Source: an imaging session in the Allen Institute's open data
# Inhibitory neurons in resting visual cortex ring to moderate gratings and fall quiet to fast ones

One might expect a stronger picture to recruit more inhibitory neurons. In the primary visual cortex of this mouse, it mostly did the reverse. While she sat still, a fast, high-contrast grating turned down six of every seven inhibitory cells and drove only a handful, nearly all of them deep. Fainter or slower gratings often made the network ring, with most cells pulsing together four or five times a second, at a tempo that rose with contrast.

Running abolished the ringing and turned the response to a slow, high-contrast grating from suppression into excitation. It did not lift the suppression by fast gratings. What these cells did with an image depended on its speed, on the animal's state and on what she had recently seen.

## The circuit and the experiment

Cortical inhibitory neurons, or interneurons, belong to several families. Parvalbumin (PV) cells inhibit the cell bodies of excitatory neurons, somatostatin (SST) cells inhibit their dendrites, and VIP cells mainly inhibit SST cells. SST cells in turn inhibit the other interneuron families (Pfeffer and colleagues, 2013). Exciting one set of interneurons can therefore quieten the rest.

This seven-month-old female carried the fast calcium indicator jGCaMP8s in inhibitory neurons of all families. Two planes were imaged together, 43 times a second, for about an hour. They held 141 usable cell bodies: 63 "upper" cells at 155 µm, in layer 2/3, and 78 "deep" cells at 300 µm, probably near the top of layer 4. No molecular labels were available, so every family name attached to these cells below is a guess.

The mouse belonged to a learning study, but on this day she simply watched, free to run on a disc. She saw 1,092 drifting gratings in eight directions, each lasting two seconds and followed by one second of grey. Contrast blocks showed 5 to 80% contrast, drifting at 1 Hz (one stripe cycle per second). Drift blocks showed 80% contrast at 1 to 15 Hz. The two kinds alternated, twice each, with six minutes of grey halfway. She was still for 638 gratings and ran through 259, mostly in the contrast blocks. The logged stimulus times were 20 seconds early; the true times and the order of conditions were recovered from the responses.

Activity is given as ΔF/F, the percentage change from a cell's baseline fluorescence. Unless stated otherwise, a response is the change from the half second before a grating to its last 1.5 seconds. In the figures, grey bands mark gratings, and error bars and coloured bands are standard errors.

## 1. At rest, gratings set the network ringing

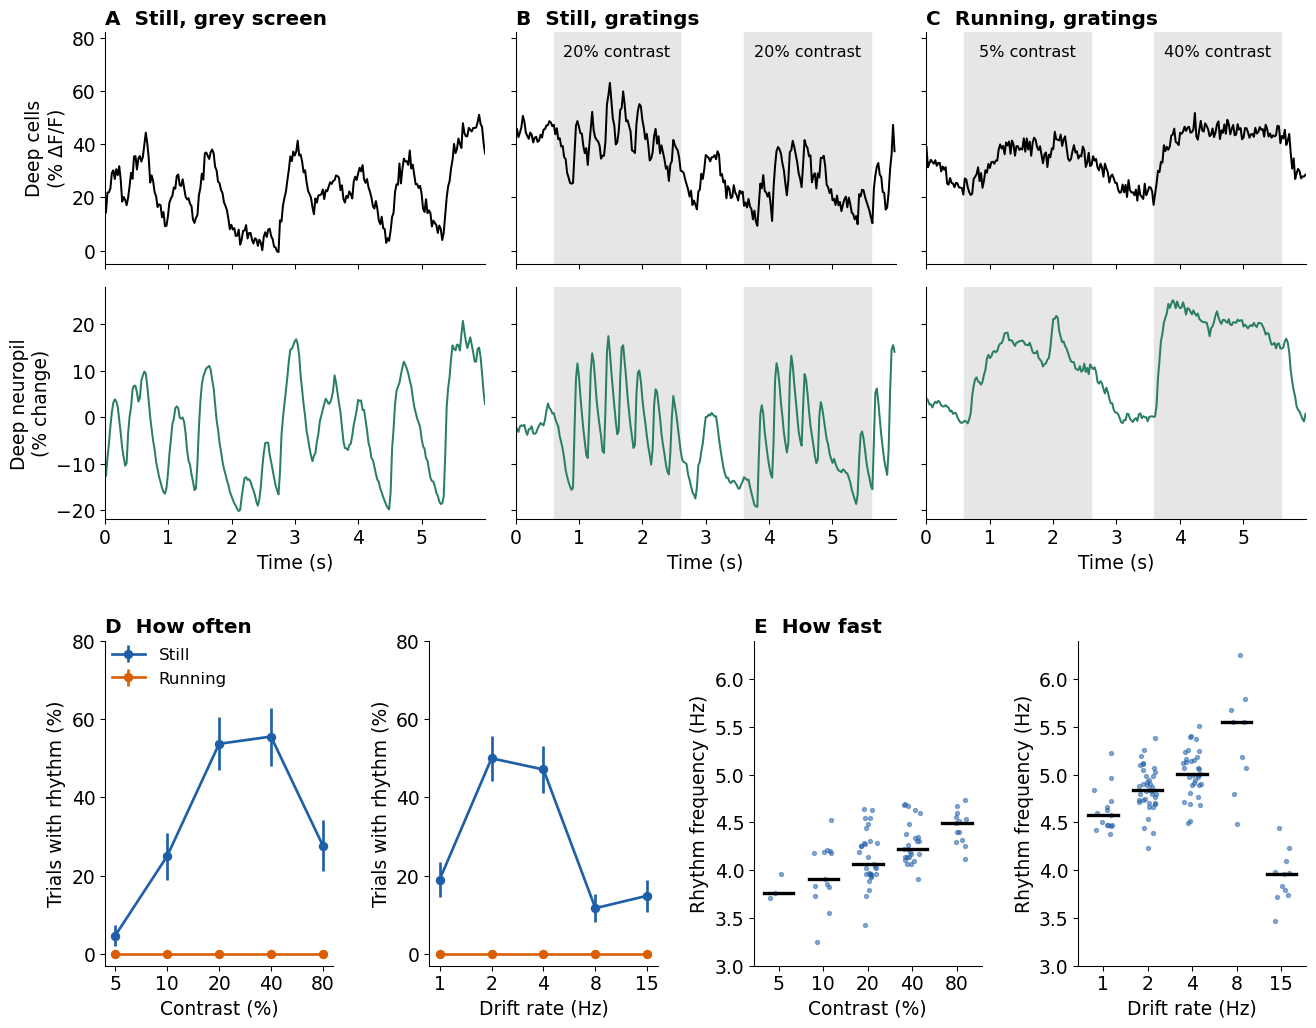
The network had three modes, shown by chosen examples in panels A to C. In front of a grey screen, the resting network rose and fell in large, irregular waves about once a second. During running, it followed slow gratings with a smooth plateau. But when a grating appeared at rest, activity often dipped for a quarter of a second and then broke into regular pulses. The pulses were clearest in the neuropil, the mesh of inhibitory axons and dendrites between the cell bodies.

A train of at least four such pulses accompanied 189 of the 638 still trials and none of the 259 running trials. It appeared in just 1 of 83 equally long stretches of rest in front of the grey screen. A typical train had five pulses and lasted a second, and the median frequency was 4.5 Hz. At moderate contrast, the first pulse typically came 0.38 seconds after the grating began.

Each cycle swung the median deep cell by 15% ΔF/F and the median upper cell by 5%, or by 10% and 2% with all the surrounding neuropil signal removed. In 110 of the 141 cells, a pulse added more light to the cell body than to the neuropil around it, so stray light is not the whole explanation. Shaking of the brain is also unlikely, since the rhythm depended on the picture and vanished when the mouse moved.

Similar 3–5 Hz oscillations are known from electrical recordings in mouse visual cortex (Einstein and colleagues, 2017), although there they also occurred at high arousal. They have been tied to the loop between cortex and thalamus (Nestvogel and McCormick, 2022). The interneurons here may follow that loop, with each pause preparing a rebound burst of thalamic input. Days of familiarity with a stimulus promote such rhythms (Gao and colleagues, 2021), but an hour of repetition did not: ringing occurred on 33% of still trials in the first half and 26% in the second.

## 2. The picture adjusts the tempo without dictating it

Ringing favoured intermediate stimuli (panel D). It occurred on 5% of still trials at the faintest contrast, on 55% at 20–40% contrast, and on only 28% at the highest. It accompanied about half of the gratings drifting at 2 or 4 Hz, but only 12–15% of those at 8 or 15 Hz.

Its frequency kept climbing even where it became rarer (panel E). The median was 3.9 Hz at 10% contrast, 4.1 Hz at 20%, 4.2 Hz at 40% and 4.5 Hz at 80%. The trend held after allowing for the half of the session and the time since the mouse last moved. Drift rates of 1, 2 and 4 Hz gave rhythms of 4.6, 4.8 and 5.0 Hz, so the cells were not simply following the stripes. The few trains at 8 Hz drift were faster still, at 5.5 Hz, while those at 15 Hz fell back to 4.0 Hz.

This is how an oscillator with its own natural period might behave. A plausible guess is that more input shortens each pause, until strong input holds the loop out of its bursting range altogether.

Ringing did not erase the picture. The direction of drift could be read from the population on 75% of held-out trials, where chance is 12.5%. Among still trials with comparable stimuli, accuracy was 83% both with the rhythm and without it.

## 3. Fast gratings suppress most interneurons

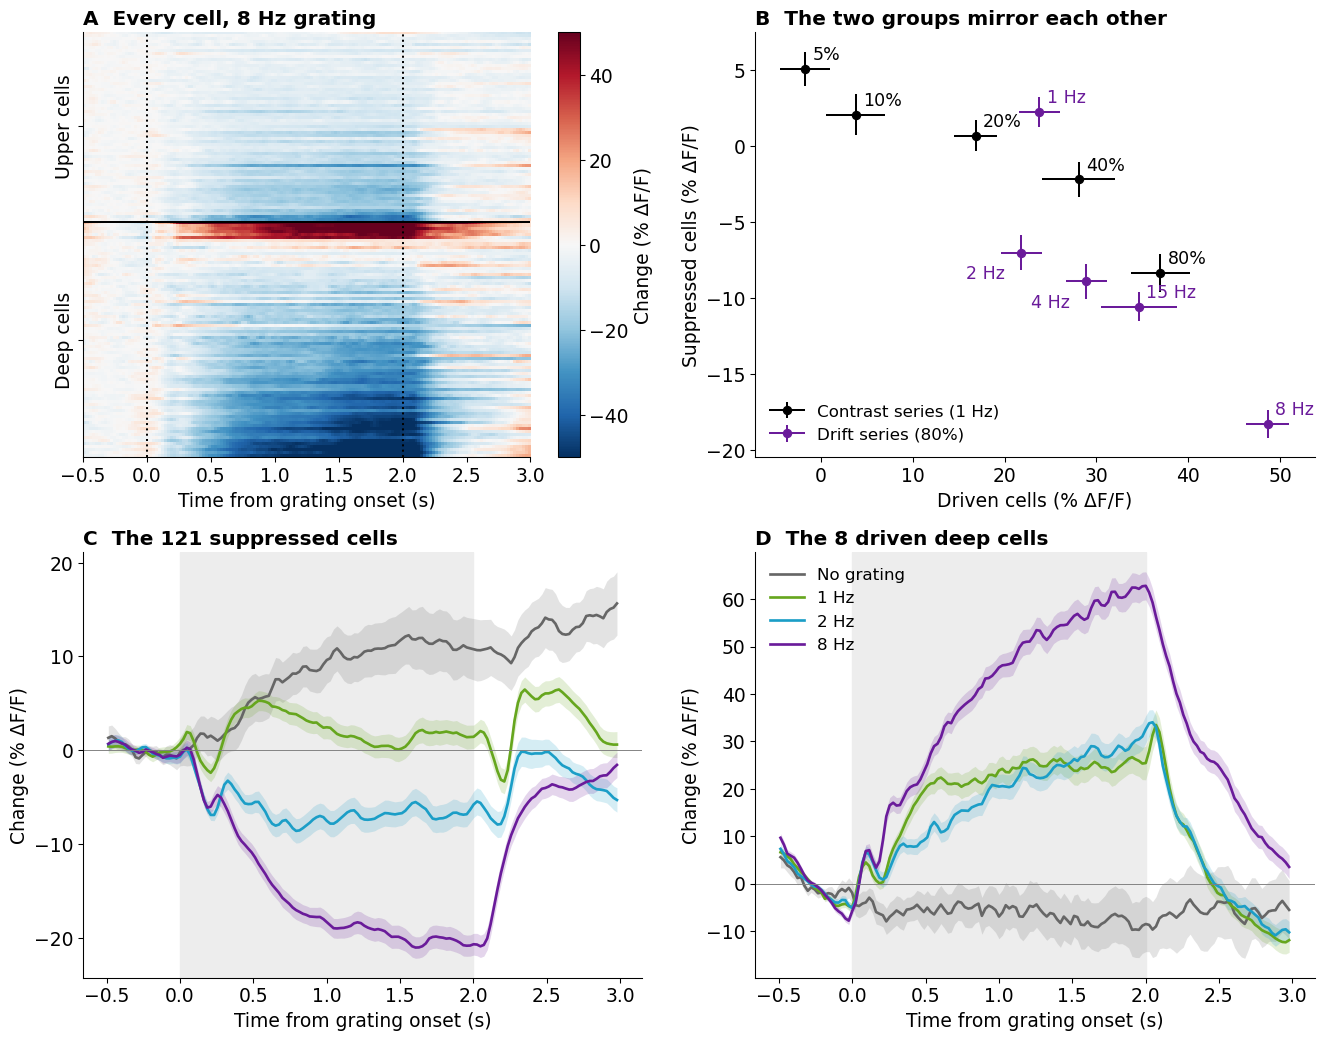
At rest, the 8 Hz grating significantly suppressed 121 of the 141 cells and excited nine (panel A). The suppressed cells lost 18% ΔF/F on average. The deep ones sank from 30% above baseline to 1% by the grating's end, close to their floor, and were halfway back about a quarter of a second later. Suppression deepened from 2 to 8 Hz and eased at 15 Hz.

The effect was stable. All 117 cells identified as suppressed in the first drift block fell again in the second, half an hour later. Subtracting the whole of the surrounding neuropil signal still left 111 suppressed.

When a grating was left out, these cells climbed by 10% (panel C), probably because one second of grey was too short for full recovery. Their 5% rise during the faintest grating is therefore no evidence of excitation. Against the long grey period, a stricter reference, 95 cells were still significantly lower during the 8 Hz grating, and about 20 were higher.

No cell was indifferent to everything shown, although silent cells may have escaped detection. A search for excitation by fast gratings alone would have dismissed most of this population as unresponsive.

VIP cells are known to be suppressed by high-contrast gratings (Millman and colleagues, 2020). They are a minority of interneurons, however, and cannot plausibly account for 86% of this sample. Other families, probably including PV cells, must take part. They could be directly inhibited, or they could lose their drive as nearby excitatory cells are suppressed. Calcium signals cannot separate the two.

## 4. A few deep cells do the opposite

Eight of the nine cells excited by the 8 Hz grating lay in the deep plane. They gained 49% ΔF/F on average, from 4% to 155% in single cells, and kept climbing for the whole two seconds (panel D). Five were unambiguous, brightening while the tissue around them dimmed. The other three appeared excited only after allowing for that dimming.

These driven cells mirrored the majority (panel B). Their response grew from nothing at 5% contrast to 37% ΔF/F at the highest contrast, and it peaked at the drift rate that suppressed the others most. Across the ten combinations of block and stimulus strength, the two groups' responses correlated at −0.88.

SST cells at about this depth prefer high contrast (Millman and colleagues, 2020), and they have the connections to inhibit the rest. It is tempting to conclude that a few SST cells shut the network down, but two results urge caution. Trial-to-trial fluctuations in the driven cells barely predicted those of their suppressed neighbours, with a correlation of −0.17 in the drift blocks and about zero at 8 Hz alone. And going from 1 to 2 Hz deepened the suppression without raising the driven cells' average response. They may be one source of suppression, or they may just share its cause.

## 5. Running reverses the response to the slowest grating only

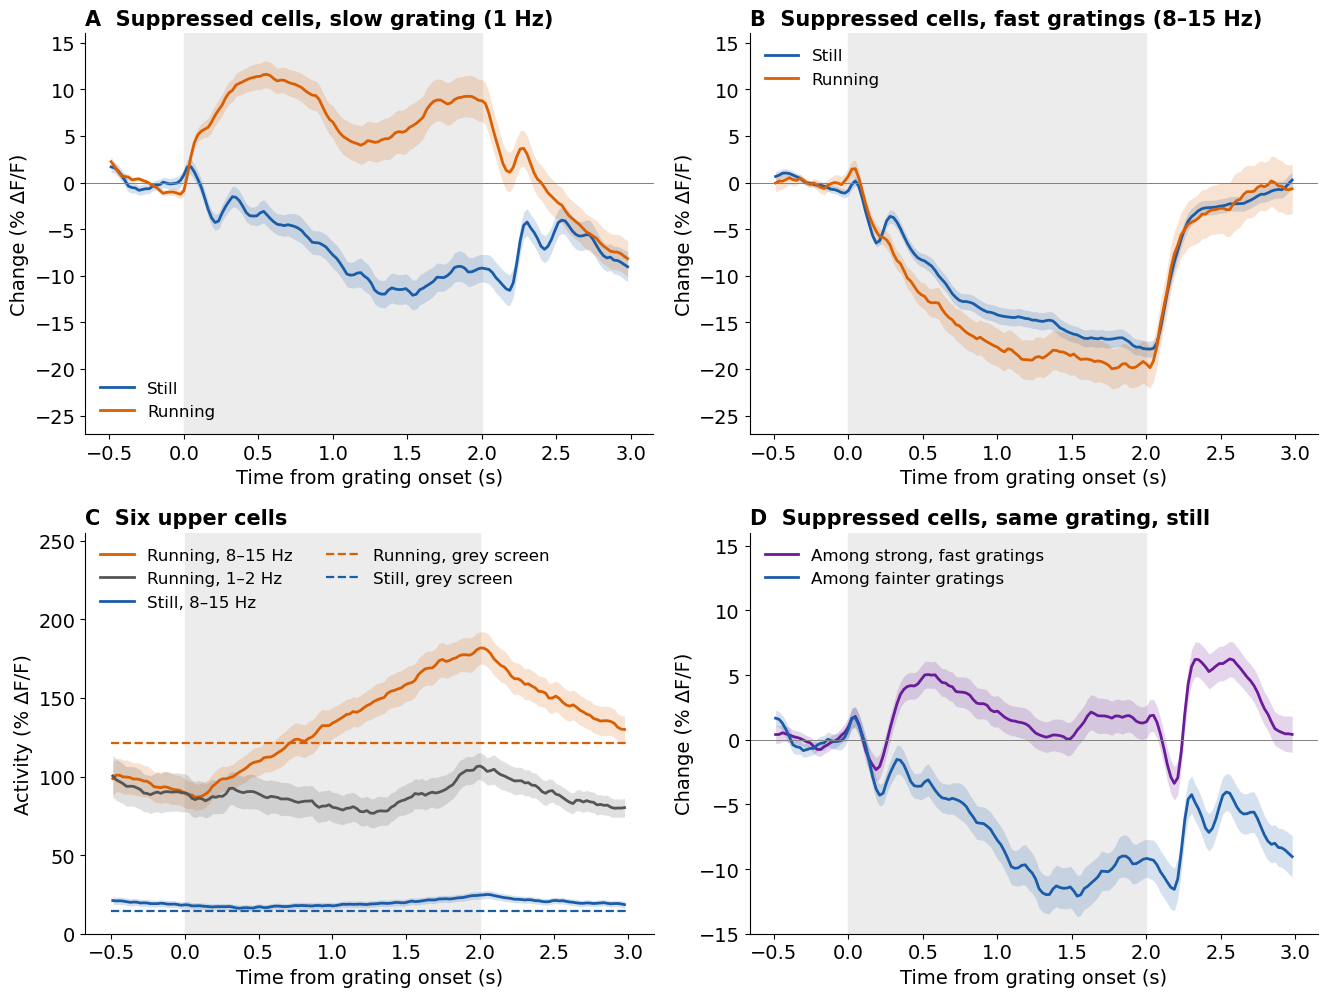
At rest, the high-contrast 1 Hz grating of the contrast blocks suppressed 95 cells and excited 16. During running, it suppressed 22 and excited 78. Thirty-nine cells switched from significant suppression to significant excitation, and none switched the other way. The average response of the suppressed majority went from −8% to +8% (panel A). This came on top of a general rise, for running lifted their activity between gratings from 24% to 43% ΔF/F.

The reversal faded quickly with drift rate. In the few running trials at 2 and 4 Hz, the response was −2% and −12%. At 8–15 Hz, the same cells fell by about 15% at rest and 18% during running, though from a higher start (panel B). Only 21 running trials had fast gratings, and the mouse ran more slowly in those blocks. But the difference survived among trials below 12 cm/s, where slow gratings gave +5% and fast ones −18%.

A common account holds that running activates VIP cells, which silence SST cells and so release everything else. If the driven cells are SST cells, that did not happen here: their response to the slow grating was 37% at rest and 43% during running. Other work has also found that the account fails when large stimuli are on the screen (Dipoppa and colleagues, 2018). More probably, running adds visual excitation that outweighs the suppression at slow drift rates but not at fast ones.

## 6. Running unlocks a response to fast gratings in six upper cells

Six upper cells broke the pattern (panel C). Movement alone excited them strongly. In front of the grey screen, they sat at 14% ΔF/F at rest and at about 120% during running, most of it in one bout. In the drift blocks, running held them near 95% between gratings. An 8 or 15 Hz grating then made them ramp up steadily, gaining a further 76 points by its end. The same gratings at rest added only 3 points, and gratings of 1 or 2 Hz during running added 4.

They were noticed during exploration, but the same six ranked highest among the 63 upper cells in each drift block taken separately. They thus report that the animal is moving and, while she moves, that the image is moving fast. One guess is that they receive fast-motion input that stays below threshold until arousal depolarises them. The gratings were not coupled to the disc, so whether they compare seen motion with self-motion is unknown.

## 7. The same grating acts differently in different company

One stimulus, 80% contrast at 1 Hz, appeared in both kinds of block. At rest, among fainter gratings, it lowered the suppressed cells by 8%. Among equally strong but faster gratings, they rose by 2% (panel D). The effect alternated with the four blocks, at −8.1, +1.1, −8.7 and +3.5%, which rules out a steady drift in the recording. Average starting levels were similar, and a gap of 9 points remained after allowing for prior activity, time and recent movement. The driven cells changed the opposite way, responding with 37% among faint gratings and 24% among strong ones.

Adaptation is one likely cause. High contrast may tire the pathway that delivers suppression, leaving the other cells freer. Interneurons are known to adapt in opposing directions, some weakening and some strengthening (Heintz and colleagues, 2022).

Part of this memory may be the trace of a single grating. The suppressed cells answered the shared stimulus with −9% after a faint grating, −3% after one like itself and +5% after a fast one. Even within the drift blocks, a preceding fast grating raised their next response by 2.5 points. It cut the driven cells' response by 17 points, about half of that because they had not yet returned to baseline. When the preceding grating was identical in contrast and drift rate, the gap between blocks shrank to under 5 points and was no longer significant. Only 34 trials qualified, so a longer memory is neither shown nor excluded.

## 8. Upper cells diverge just before the mouse moves

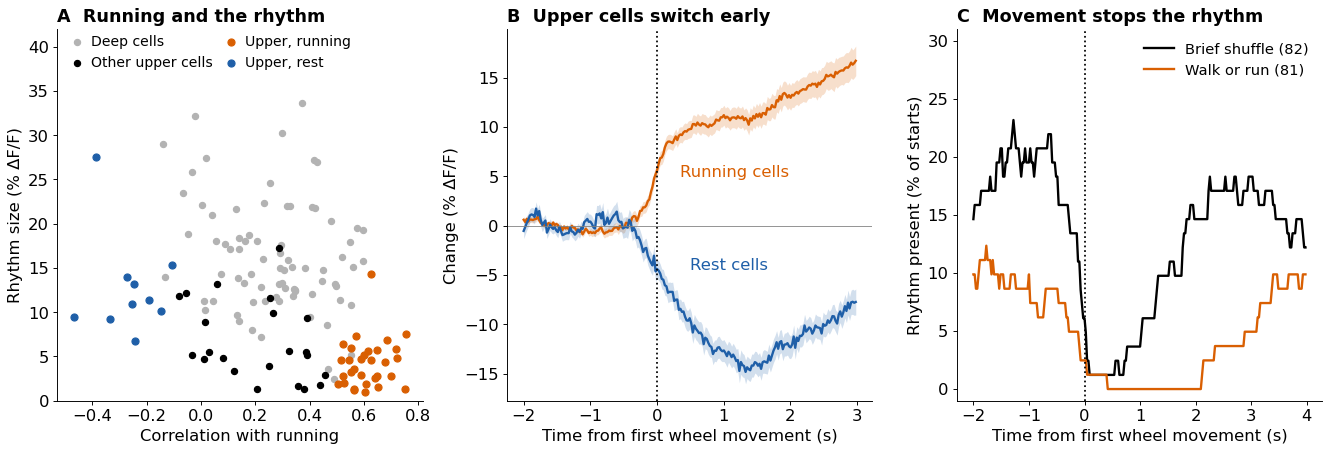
Upper cells differed widely in their relation to behaviour (panel A). Thirty-one of the 63 followed running closely, with correlations above 0.5, while ten preferred rest. These preferences held across the two halves of the session and in front of the grey screen. Most deep cells also rose with running, but more loosely: their median correlation was 0.3, and only 9 of the 78 exceeded 0.5.

The more an upper cell favoured running, the less it joined the rhythm (rank correlation −0.50). Running cells pulsed by a median of 4% ΔF/F and rest cells by 11%. Deep cells showed no reliable relation. Bugeon and colleagues (2022) found a similar trade-off among genetically identified interneurons and linked it to their acetylcholine receptors. By analogy, the running cells here may be VIP or neurogliaform cells that acetylcholine excites.

Across 163 starts from rest, the two groups began to diverge about 0.3 seconds before the disc turned (panel B). In the last 0.2 seconds, running cells were already up by 3% and rest cells down by 3%. The early rise was the same before a brief shuffle as before a sustained walk. It therefore looks more like a general alerting signal than a plan to run, although unrecorded changes of posture could have come first.

The ringing stopped even for a shuffle (panel C). The rhythm was present 13% of the time shortly before starts and 1% of the time just after. Rest returned more slowly. Running cells took about two seconds to lose half their extra activity. Gratings evoked the rhythm on 20% of still trials within five seconds of a movement, and on 52% of the few that followed more than 40 seconds of stillness.

## What this suggests

In this one mouse, two influences seem to govern the inhibitory network. Movement, or the unmeasured arousal that comes with it, is most visible in the upper cells and decides whether a moderate stimulus produces shared pulses or a steady response. Stimulus strength and speed decide which cells are active, shifting activity from the many to the few.

Fewer active interneurons need not mean less inhibition onto excitatory cells, which were not recorded. If the family guesses are right, a fast grating moves inhibition away from their cell bodies and onto their dendrites. Identifying the driven deep cells, and silencing them during an 8 Hz grating, would test whether they really quieten the rest.

